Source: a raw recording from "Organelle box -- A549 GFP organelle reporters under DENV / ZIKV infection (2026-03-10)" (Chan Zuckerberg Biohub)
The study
Live A549 human lung adenocarcinoma cells, each well carrying one GFP-tagged organelle marker, were filmed in 3D on a spinning-disk confocal in wells given dengue virus, Zika virus or no virus. For this marker the archive holds 16 dengue fields (well C4), 16 Zika fields (D4) and 31 uninfected fields (A4, B4).

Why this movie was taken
It is one field of dengue well C4, part of a systematic collection and not chosen for what it shows; it may be uneventful. Left panel: GFP-tagged SLC3A2, a plasma-membrane marker, as a maximum projection that may not span the whole cell depth (gamma 0.7, fixed contrast, brightest parts can saturate). Right panel: label-free phase of the same field, one plane, reconstructed from brightfield. Scale 0.353 µm per pixel. Only 4 frames, at 0, 6, 12 and 18 h after the first frame; filming began a few hours after virus was added, dose not given. No channel reports which cells are infected. Cells can move, divide or detach unseen between frames; bleaching, drift and focus are uncorrected. Fields of one well may overlap and are not independent replicates.

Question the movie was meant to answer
Do the SLC3A2 signal, cell shape, cell number or phase appearance change over 18 h in a dengue-treated well, and does any change differ from that in uninfected or Zika wells?

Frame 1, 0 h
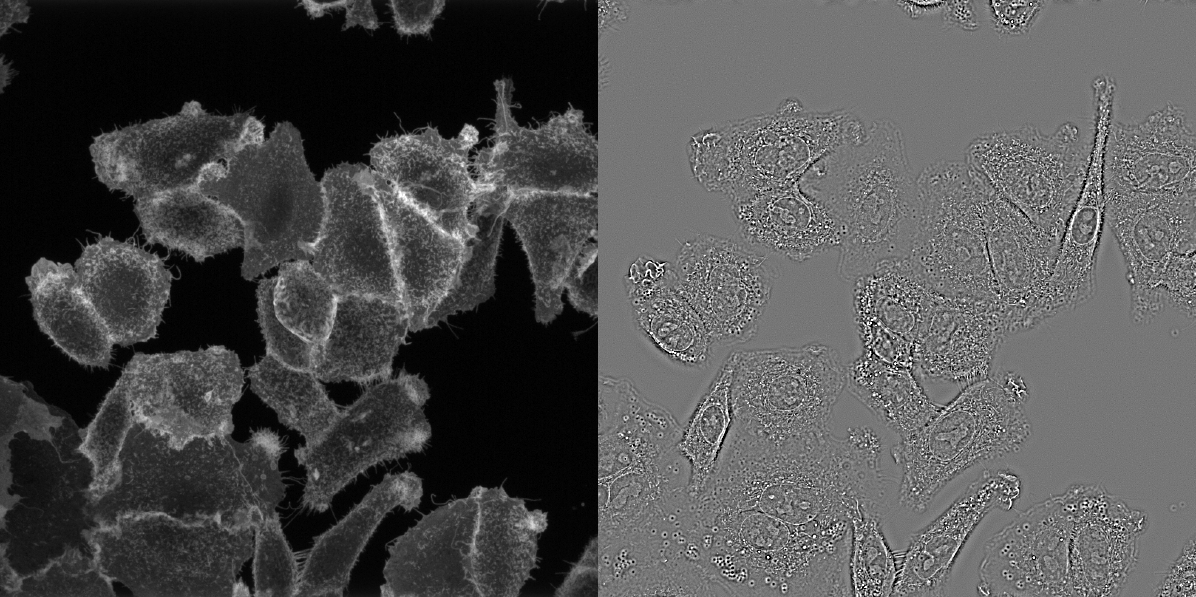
These A549 cells, derived from human lung adenocarcinoma, carry GFP on SLC3A2 (CD98 heavy chain). In other work, this glycoprotein pairs with light chains such as LAT1 and xCT to bring amino acid transporters to the cell surface, and it also binds β-integrins, linking nutrient uptake to adhesion. Dengue enters by endocytosis, replicates on ER membranes and buds into the ER, so any effect on this marker would probably be indirect, through altered synthesis, trafficking, adhesion or survival. The experiment asks whether the cell surface changes as infection would progress.

The cells are now attached and mostly well spread, in loose islands with open substrate between them. SLC3A2 outlines each cell and decorates short surface projections, probably microvilli, as well as fine filopodia or retraction fibres at free edges. Signal is strongest along contacts, where two membranes lie together and may stand upright, so brightness there need not mean enrichment. Some cells are dimmer and smoother, suggesting differences in expression or surface folding. Phase shows intact nuclei with nucleoli, granular cytoplasm and, in some of the cells, round vesicles or droplets; a few cells are narrow and elongated. Widespread rounding or lysis is absent, but with virus added hours earlier, this is not an uninfected baseline, and infected cells cannot be identified.

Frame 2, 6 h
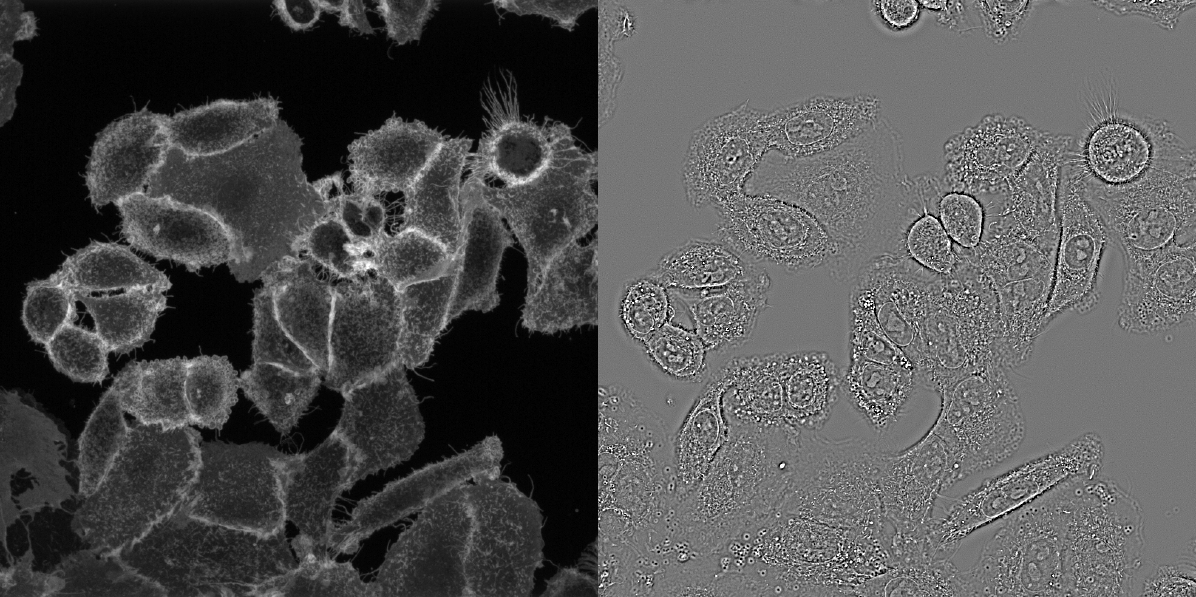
The culture is mainly proliferating and rearranging, so dengue has not visibly halted the cell cycle across this field. The isolated pair at the left is now a tight four-cell cluster, and the broad cell below it has been replaced by two neighbours sharing a fresh contact; both probably reflect divisions missed between frames. Two small, smooth, rounded cells side by side in the central island look like daughters finishing division. A sphere near the right-hand island still holds long SLC3A2-bearing retraction fibres, which favours mitotic rounding over death, although no chromosome marker confirms it. The dark centres of these round cells probably mean their tops lie outside the projected depth, rather than loss of surface SLC3A2.

Several cells, including the new pair, now carry small ring-shaped blebs at their margins, where membrane may be bulging from a weakened cortex; this could be respreading after division or stress. The large dim cell stays dim and smooth as it spreads, pointing to a stable cell-to-cell difference. No consistent SLC3A2 loss or widespread lysis appears.

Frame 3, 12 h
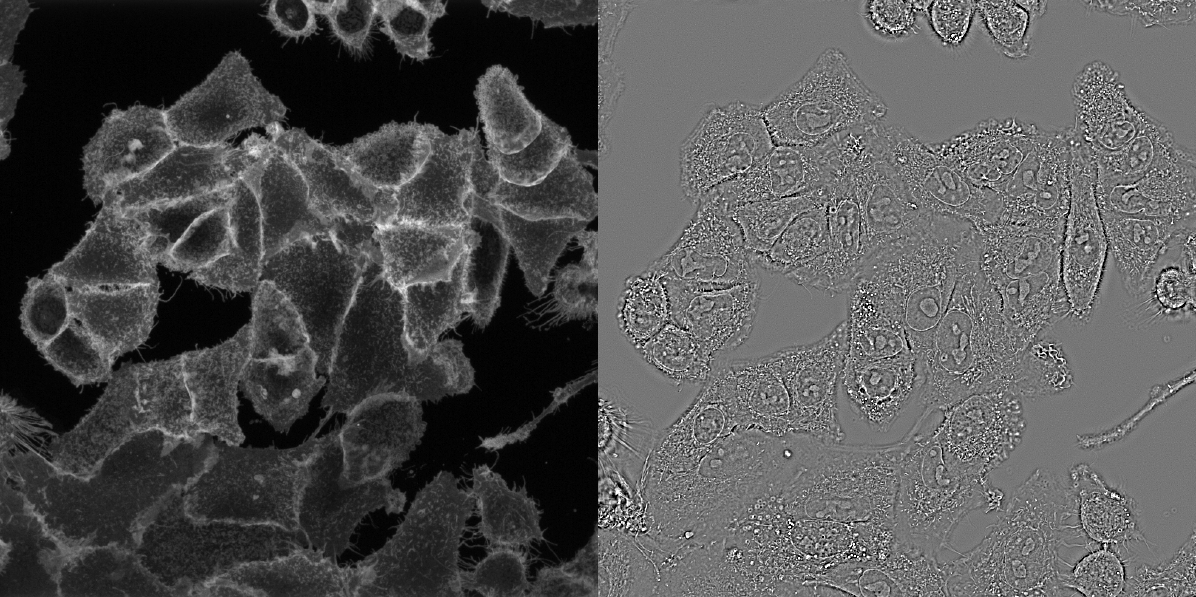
The culture keeps dividing and is closing up into a more continuous sheet. The sphere near the right-hand island has given way to two spread cells sharing a curved SLC3A2-rich contact, strengthening the mitotic reading. The smooth round pair in the centre is gone and flattened cells with nucleoli fill that site, fitting daughters that re-entered interphase and respread. The left and central islands now touch, probably through spreading and migration as much as division.

The large dim cell can no longer be picked out; smaller, more textured cells occupy its place. It may have divided, moved or been overlapped, so my claim that its dimness is a stable trait remains untested.

At the lower right, one of the two broad neighbours appears to have divided. In its place are two rounded cells joined by a thin bridge, probably a late cytokinetic bridge, and fine SLC3A2-bearing retraction fibres still tie them to the other neighbour, which stays flat with a normal nucleus. One of two broad, dim cells in the central island ends in a coarsely folded, SLC3A2-covered cap. Several healthy-looking cells carried such caps at 0 h, so it more likely marks a ruffling or retracting end than injury. Most cells still show surface SLC3A2, with no field-wide cytopathic change.

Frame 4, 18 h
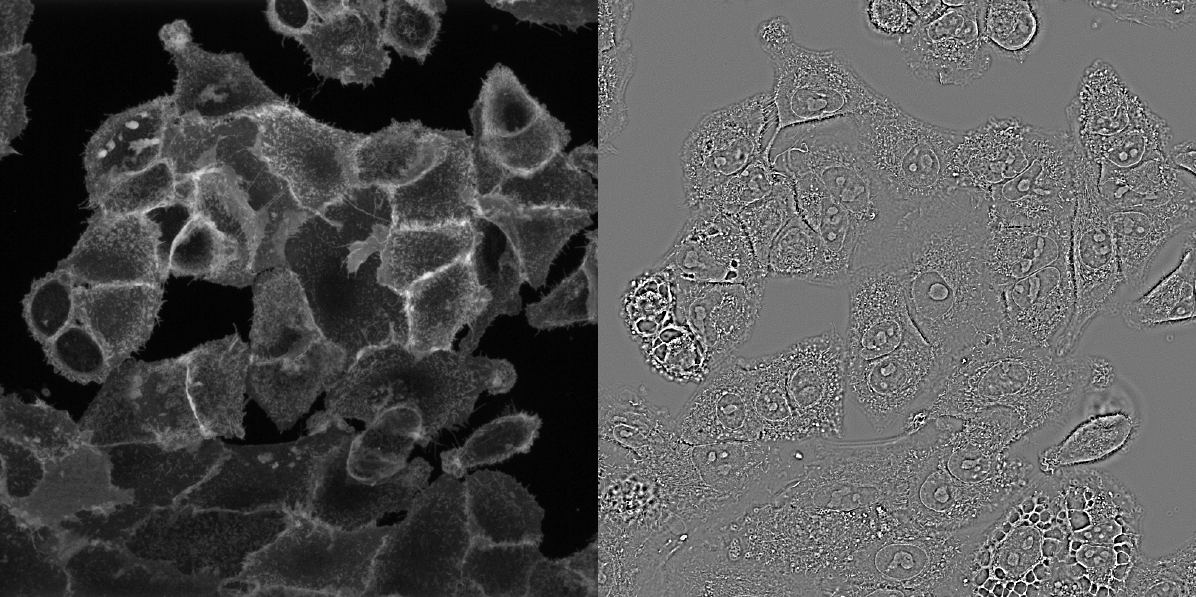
Some cells are now strongly vacuolated, the clearest departure so far, while the island around them keeps rearranging. Three cells at the lower right are packed with large, foam-like compartments, many about 2 to 3 µm across and some larger, around intact nuclei: the broad cell, and two cells with a straight SLC3A2-bearing contact that occupy the place of the bridged pair and are probably those daughters, now respread. The compact pair in the left cluster has similar compartments, and one of its neighbours a few. None of these cells showed such foam at 12 h, so it formed within six hours. Their outlines still carry SLC3A2, and no clear SLC3A2 rims surround the lower-right compartments, giving weak evidence against a plasma-membrane origin because the projection may miss some depth. Swollen ER or endolysosomes are plausible. Zika can cause ER-derived vacuolation in other work (PMC6971992), but stress unrelated to infection could look alike.

In the central island, the two broad cells have separated rather than merged. The one with a single large nucleolus now fills the gap as a broad, dim cell with sparse surface projections, while its partner has probably slid to the island's lower edge, still trailing its folded cap. Neighbours extend thin fibres and a lamella-like sheet across the dim cell, suggesting active migration. SLC3A2 persists on most cells, without widespread detachment or lysis.

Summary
A549 cells carry SLC3A2 on their surface, where, in other work, it supports amino acid transport and integrin adhesion (PMC10562705). Dengue replicates on ER membranes, so it would probably affect this marker only indirectly. At 0 h the cells form loose, attached islands, with SLC3A2 outlining contacts, short projections and fine edge fibres. By 6 h the left pair has become a four-cell cluster and several cells are round. One sphere still holds retraction fibres and is followed at 12 h by two spread cells sharing a contact, probably a completed division; at the lower right, another pair is still joined by a thin bridge at 12 h. Between 6 and 12 h the left and central islands join as cells spread and migrate. At 18 h that island is still rearranging, while three lower-right cells, probably including the bridged pair, and the compact pair in the left cluster contain large foam-like compartments, around nuclei that still look intact at lower right. Most of the culture therefore keeps growing and stays attached, while a few cells undergo a marked internal change. Infection status is unknown throughout.

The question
Partly. Within this field, nuclei countable by eye away from the top edge rise from about 26 to about 40, mostly by 12 h, and cell-covered area from about 55% to 69%, although migration across the field edges contributes. Shapes change through rounding, respreading and island closure. Phase changes most at 18 h, when a few cells become strongly vacuolated. SLC3A2 is not relocated or lost outright, but its mean signal per cell-covered area falls by about 15%.

Between wells, there are only hints. In two other dengue fields a few cells were also foamy at 18 h; a Zika field had vacuolated cells from 12 h; two uninfected fields had droplet-laden cells but no comparable foam. Mean SLC3A2 signal fell by about 20% and 5% in the other dengue fields and 10% in the Zika field, but rose by about 2% and 17% in the uninfected ones. Bleaching alone therefore fits poorly if exposure was equal, but crowding, cell height and well differences could contribute. With so few fields, not independent within a well, and no infection marker, neither change can be attributed to dengue, and the continued growth cannot be attributed to low infection.

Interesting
1. Vacuolation affects neighbours at 18 h, while adjacent cells look ordinary. Shared lineage, local viral spread or local stress could explain this. The vacuolation is clear and arose after 12 h; its cause is not clear. The bubbles beside the left pair at 0 h look like an SLC3A2-covered surface cap that was gone by 6 h, and uninfected cells carry similar caps, so they are probably unrelated. Test with viral-antigen staining, ER and LAMP1 markers, and frequent imaging in all conditions.

2. Broad, thin cells are often dim and smooth (0, 6 and 18 h). Spreading may unfold microvilli and dilute SLC3A2 per area, or expression may differ. The association is moderately convincing. Test with total SLC3A2 per cell in full-depth stacks and a general membrane dye.

3. Bright SLC3A2 patches lie within the outlines of several cells, most strikingly one at the upper left at 12 and 18 h. These could be internalised SLC3A2, retained secretory cargo or ruffles on the upper surface; my confidence is low. Patches also occur in an uninfected field, so they need not reflect infection. Test with optical sections, surface-only antibody labelling and endosome or Golgi markers.

